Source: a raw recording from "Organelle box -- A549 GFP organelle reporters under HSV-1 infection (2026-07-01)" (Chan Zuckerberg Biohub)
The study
Live A549 human lung adenocarcinoma cells, each well carrying one GFP-tagged organelle marker, are left uninfected or infected with mCherry-tagged herpes simplex virus 1 (HSV-1) at MOI 3 and imaged by spinning-disk confocal.

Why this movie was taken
It is one of 16 infected fields filmed with this marker (9 uninfected fields are in well A2), collected to record organelles with and without virus; it was not picked for what it shows. Four panels of one field: top left, GFP-tagged H2BC21, a histone marking chromatin (maximum projection, which may not span the cells' whole depth); top right, label-free phase computed from brightfield (one plane); bottom left, viral mCherry, which fills infected cells (one plane); bottom right, Hoechst, DNA (one plane). Seven frames, at 0, 3, 6, 9, 12, 15 and 18 h after virus was added; 0.351 µm per pixel. Cells can move, divide or detach unseen between frames. Fluorescence has fixed contrast and gamma 0.7, and the brightest parts can saturate. Bleaching, drift and focus are uncorrected. Fields of one well may overlap and are not independent replicates.

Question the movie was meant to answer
No specific question is stated; broadly, do chromatin, nuclear and cell appearance and the viral mCherry signal change over 18 h after virus is added, and if so when and in which cells?

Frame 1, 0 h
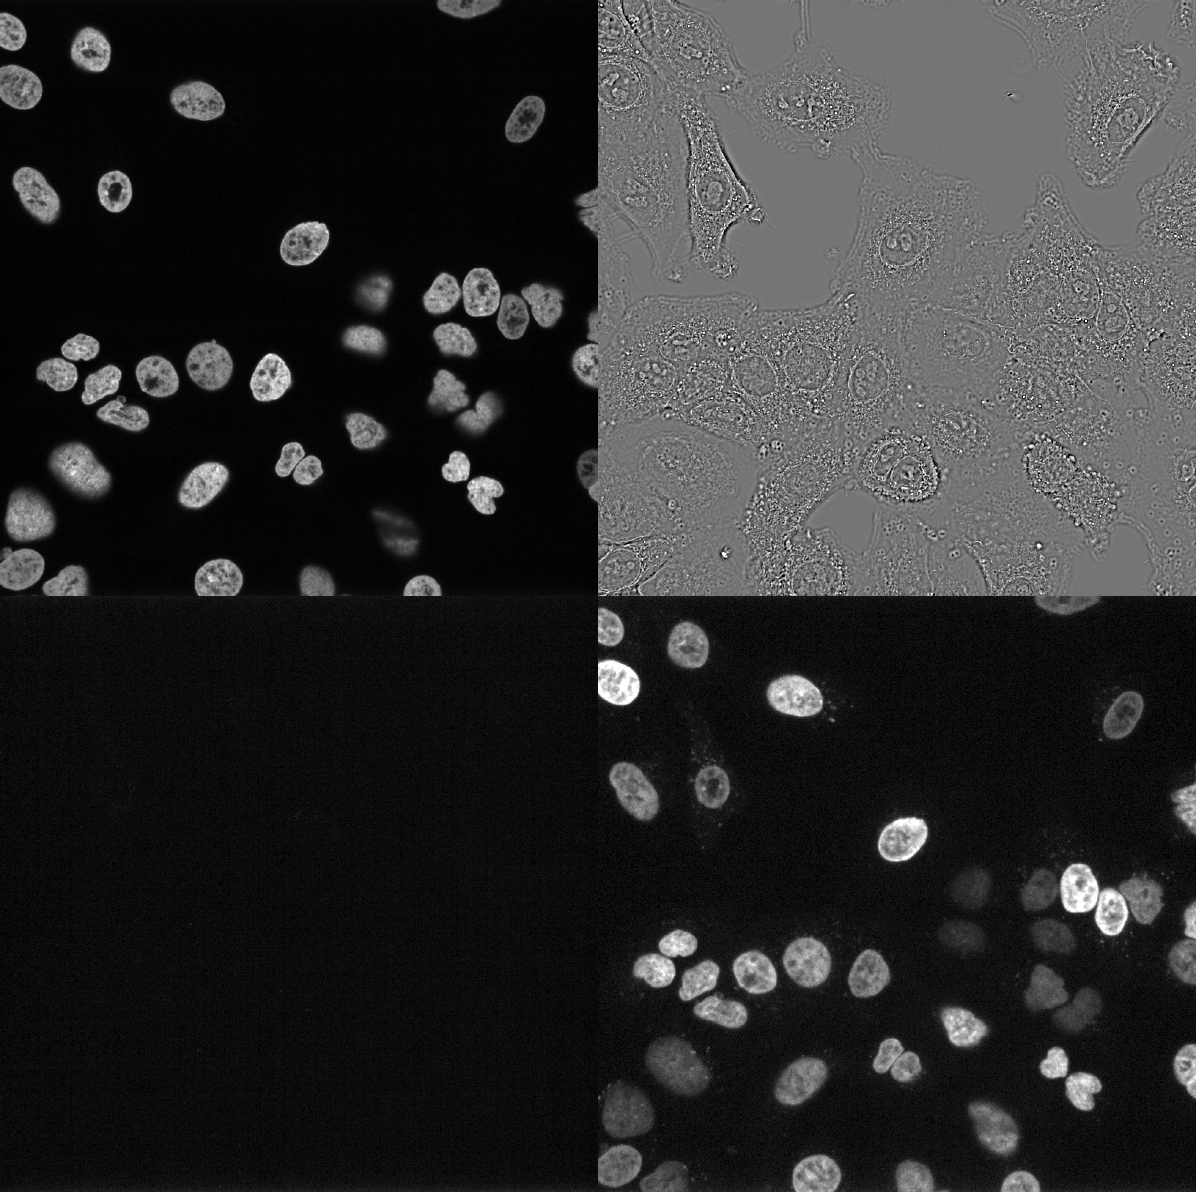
These A549 lung cancer cells are in their uninfected working state: they are spread, attached and running interphase nuclei, with no sign yet of viral gene expression. H2BC21-GFP packs with DNA into nucleosomes, so it maps chromatin. It shows fine-textured nuclei with dark holes that match the nucleoli, where ribosomes are assembled, seen as dense bodies in phase. Hoechst outlines the same nuclei, but its brightness varies between cells, probably through dye uptake, DNA content and depth in its single plane. Several nuclei are lobed or paired, and one compact cell in the lower crowd appears binucleate, which is plausible for an aneuploid tumour line. No condensed mitotic chromosomes are evident. The cells form a crowded sheet below and lie sparser above, with thin spread margins and granules around their nuclei.

Viral mCherry is essentially at background, as expected because virus has only just been added and the reporter must be newly made. In other work, HSV-1 capsids travel along microtubules to nuclear pores and release their DNA into the nucleus, where replication compartments grow and push host chromatin toward the rim. The experiment can therefore ask which cells switch on mCherry, when, and whether their chromatin, nucleoli and attachment change with it.

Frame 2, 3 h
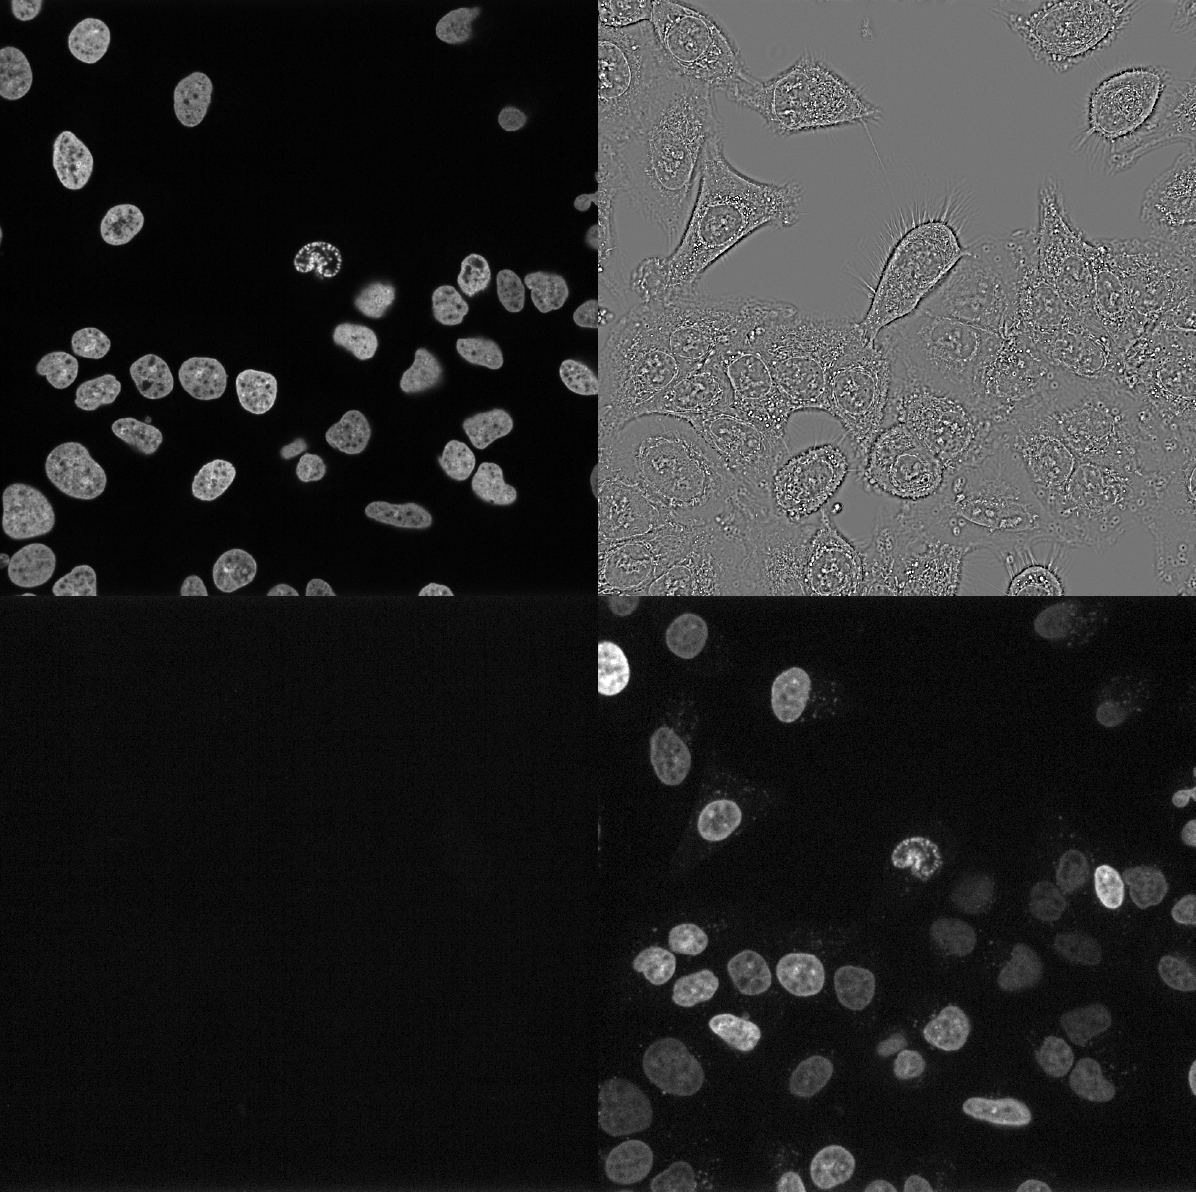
Several cells are pulling in their margins, and one cell has just begun to make viral reporter. The well-spread cell above the crowded sheet has contracted into a narrow body trailing retraction fibres, the thin strands left at old adhesion sites. Other sparse cells have compacted too, still without detectable mCherry. Uninfected fields spread further over the same interval, while this field and others in its well shrink back. Infection or a difference between wells therefore explains the retraction better than ordinary motility.

In the contracted cell, chromatin has condensed from a smooth oval into a notched nucleus of dense beads, many along the rim; H2BC21-GFP and Hoechst agree. Uninfected cells of this line show very similar beaded nuclei among their dividing cells, so prophase is the likeliest reading, though early apoptosis or a viral effect is not excluded.

The reporter-positive cell is a tapered one at the upper edge of the sheet's right side, where mCherry rises barely above background in the cell's shape. Its nucleus already has enlarged chromatin-poor spaces inside a brighter rim, possibly early replication compartments, although nucleoli could contribute. Most other nuclei keep their interphase texture, so no field-wide chromatin response has begun. Absent mCherry does not exclude entry, because incoming genomes precede reporter. Hoechst also dims in uninfected fields, so the dimming here need not mean DNA loss.

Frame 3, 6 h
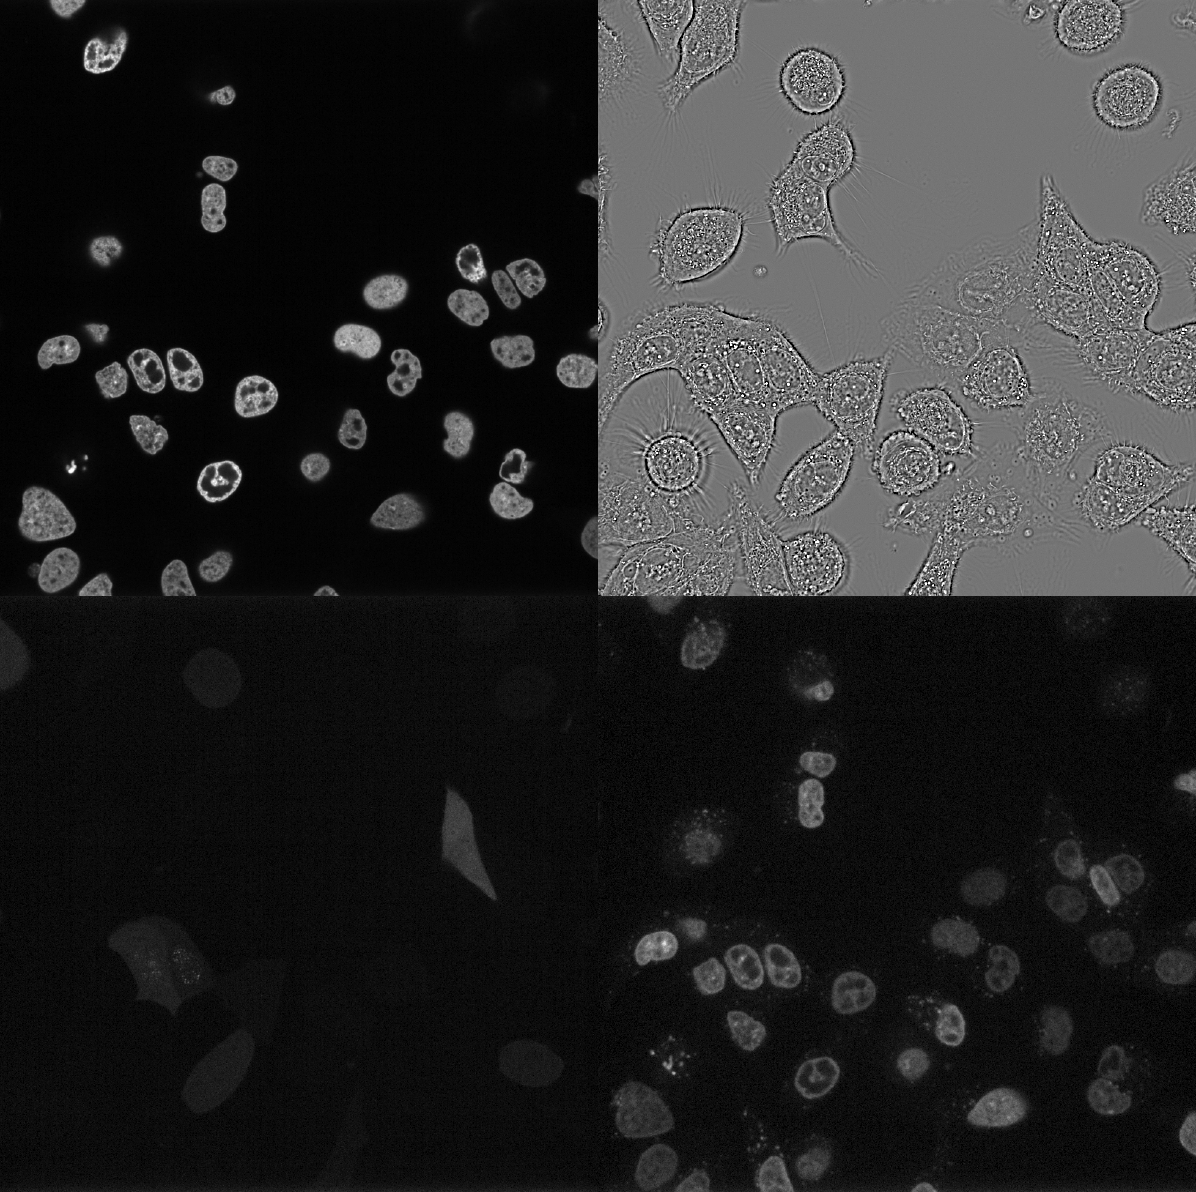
Infection is now productive in a first wave of cells: they are making viral mCherry and several have rearranged their nuclei. The signal is strongest in the narrow, tapered cell at the right of the sheet, the same cell that showed a trace at 3 h. It is next strongest in a neighbouring pair on the left and in a cell at the field's upper-left edge, then in an elongated cell below the pair and a round cell above the sheet. In the pair, fine mCherry spots already gather over the nuclei, so the reporter or a product carrying it is not evenly spread.

In the tapered, paired and elongated cells, chromatin has pulled into a rim and strands around large spaces, which Hoechst also shows as dim. These are probably viral replication compartments displacing host chromatin. The elongated cell's nucleus was fine-textured at 3 h, so it remodelled within one interval.

Some hollowed nuclei have little or no mCherry, so remodelling may precede detectable reporter. Many nuclei still look interphase, perhaps through later entry or no infection.

Cells are also retracting and rounding, opening gaps in the sheet. One mCherry-negative cell, spread over a large smooth nucleus at 3 h, is now a ball pinned by retraction fibres and holds bright chromatin fragments; mitosis or apoptosis is possible. The beaded cell can no longer be identified, so whether it divided or died is unknown.

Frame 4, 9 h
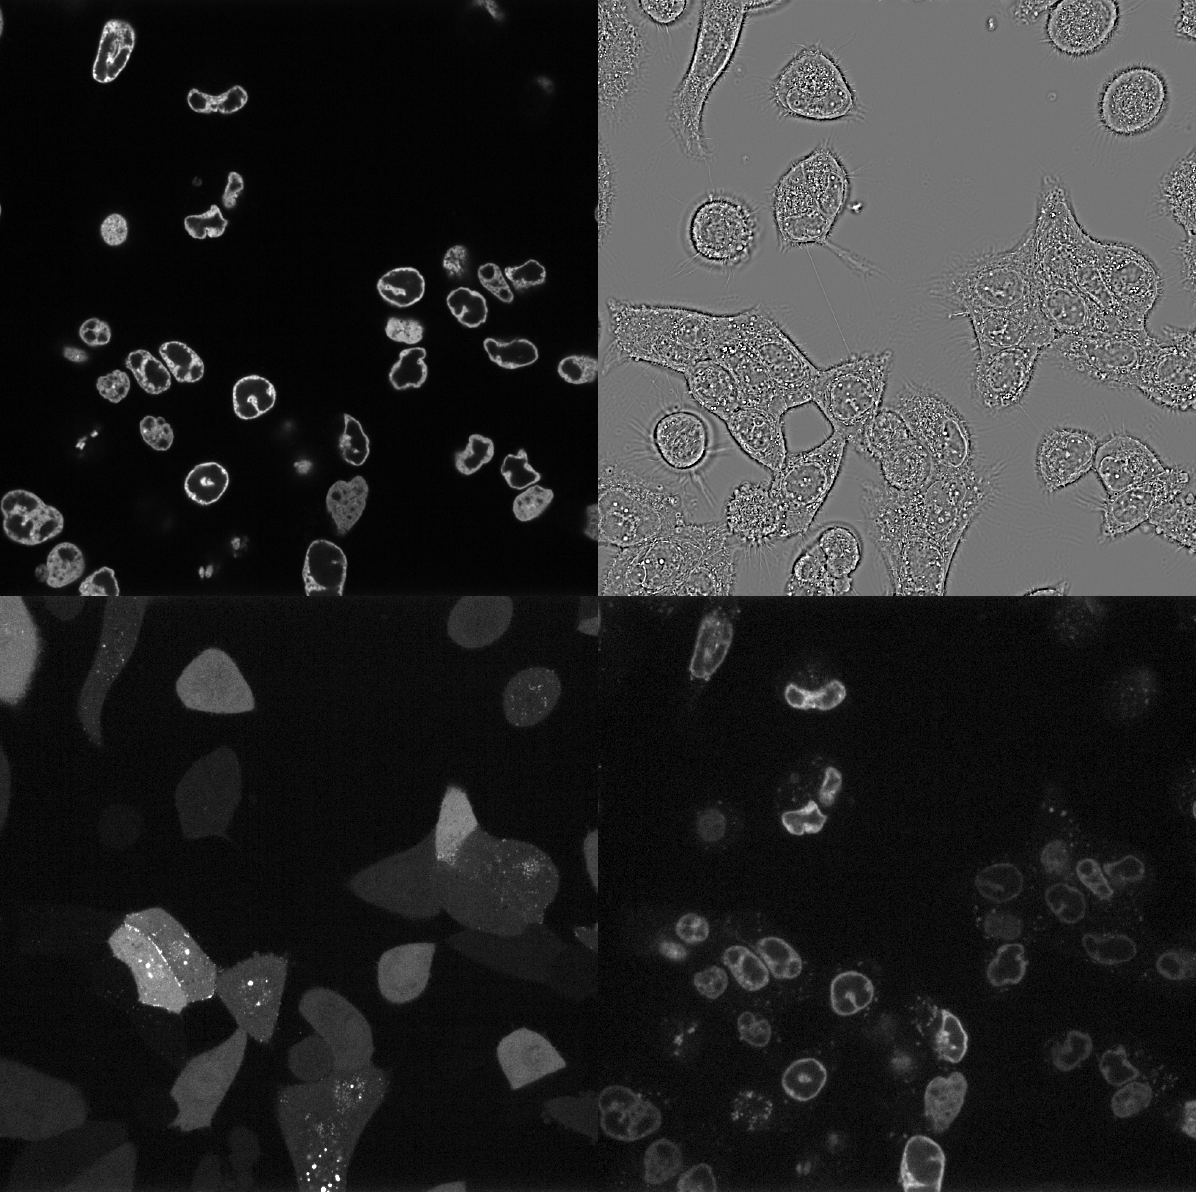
Infection has spread from the first wave to much of the field, and viral takeover of the nucleus is now the commonest state. Many more cells make mCherry, and the early pair on the left has brightened strongly. Several nuclei that were fine-textured at 6 h, including those in the right-hand cluster, now have thin chromatin rims with a few inward strands. Hoechst shows the same pattern, consistent with replication compartments enlarging and merging.

Two joined cells above the sheet have hollow, distorted nuclei but faint mCherry, strengthening the idea that remodelling can precede abundant reporter. The mCherry spots over the left pair's nuclei are now brighter, similar spots have appeared in the right cluster and other cells, and a new line of spots marks the pair's shared border. Viral assembly and junctional delivery are possible, but this marker cannot establish either.

Rounding is not uniformly terminal: the round cell above the two joined cells has apparently respread while gaining mCherry. The mCherry-poor cell with bright chromatin fragments remains round at both time points. That is long for a normal division, but it keeps a smooth outline and its retraction fibres, so a stalled mitosis is as plausible as apoptosis. In other work, cells making the viral protein ICP0 before division stall in early mitosis (PMC3447814).

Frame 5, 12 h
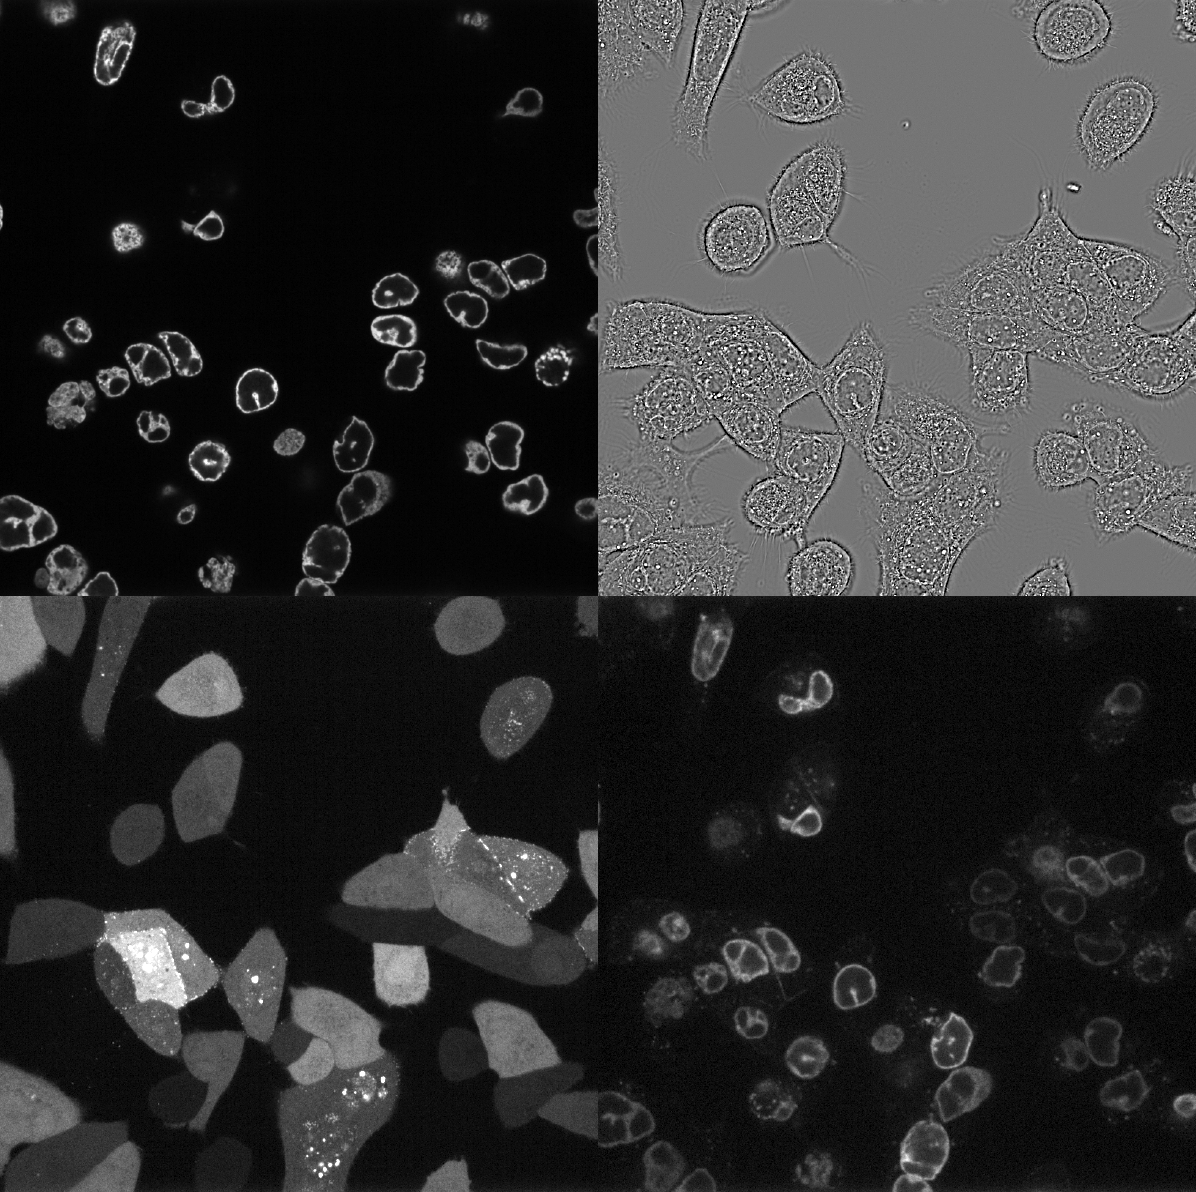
Infection is now nearly field-wide, and late-starting cells are catching up as the first wave keeps making viral protein. The two joined cells above the sheet, already hollow-nucleated at 9 h, have now gained clear mCherry, which supports remodelling ahead of abundant reporter. In the left pair, one cell has become near-saturated and a neighbour below has switched on.

Chromatin is still retreating to the rim: in the right-hand cluster and the lower-right group, nuclei textured at 9 h are now hollow. Another nucleus near the right margin has a beaded rim, so its marginal chromatin may be breaking up or condensing.

A second line of mCherry spots has formed along a border in the right cluster, so junctional accumulation recurs, though virions cannot be inferred from it. Most cells remain attached.

The apoptosis reading weakens: the round cell's place is empty, and an attached, mCherry-poor cell with lobed chromatin lies beside it. If they are the same cell, it may have left a disrupted mitosis and respread.

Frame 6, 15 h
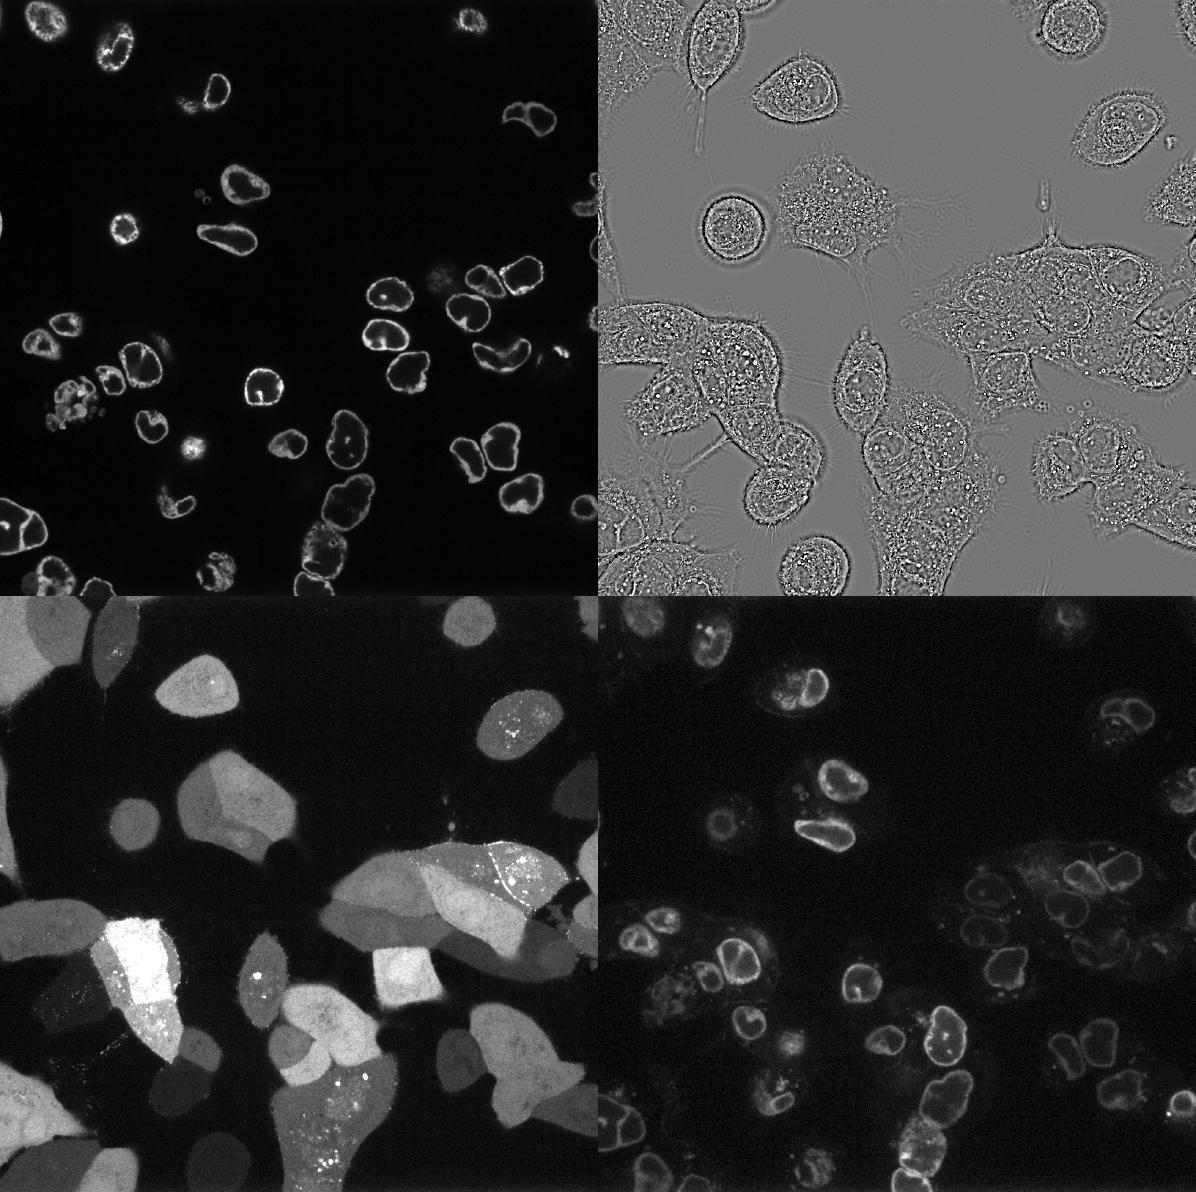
The infection is moving from nuclear takeover toward cell damage, though most cells remain attached. Late nuclei are still converting: the left-hand round cell above the sheet had speckled chromatin at 12 h and now has a beaded rim. The two joined cells beside it have instead flattened out again, and both hollow nuclei lie in view, so remodelled cells can still spread.

In the left pair, the brightest cell has saturated with mCherry and the neighbour below has brightened sharply. The pair's other cell has shrunk from a broad body to a narrow mCherry strip along its partner, and its hollow nucleus has nearly vanished from GFP and is diffuse in Hoechst. The cell is therefore probably being displaced out of the sheet or is dying.

Below them, a probably hollow-nucleated cell has shrunk around a compact chromatin clump, suggesting nuclear collapse and death. The beaded nucleus near the right margin is reduced to small bright pieces in both GFP and Hoechst while its cell stays attached, which favours breakdown with condensation.

The long upper-left cell has retracted its process, leaving a thin tail. The right-cluster border line persists. The lobed cell beside the left pair remains mCherry-poor but now carries fine spots, possibly viral particles or debris from neighbours.

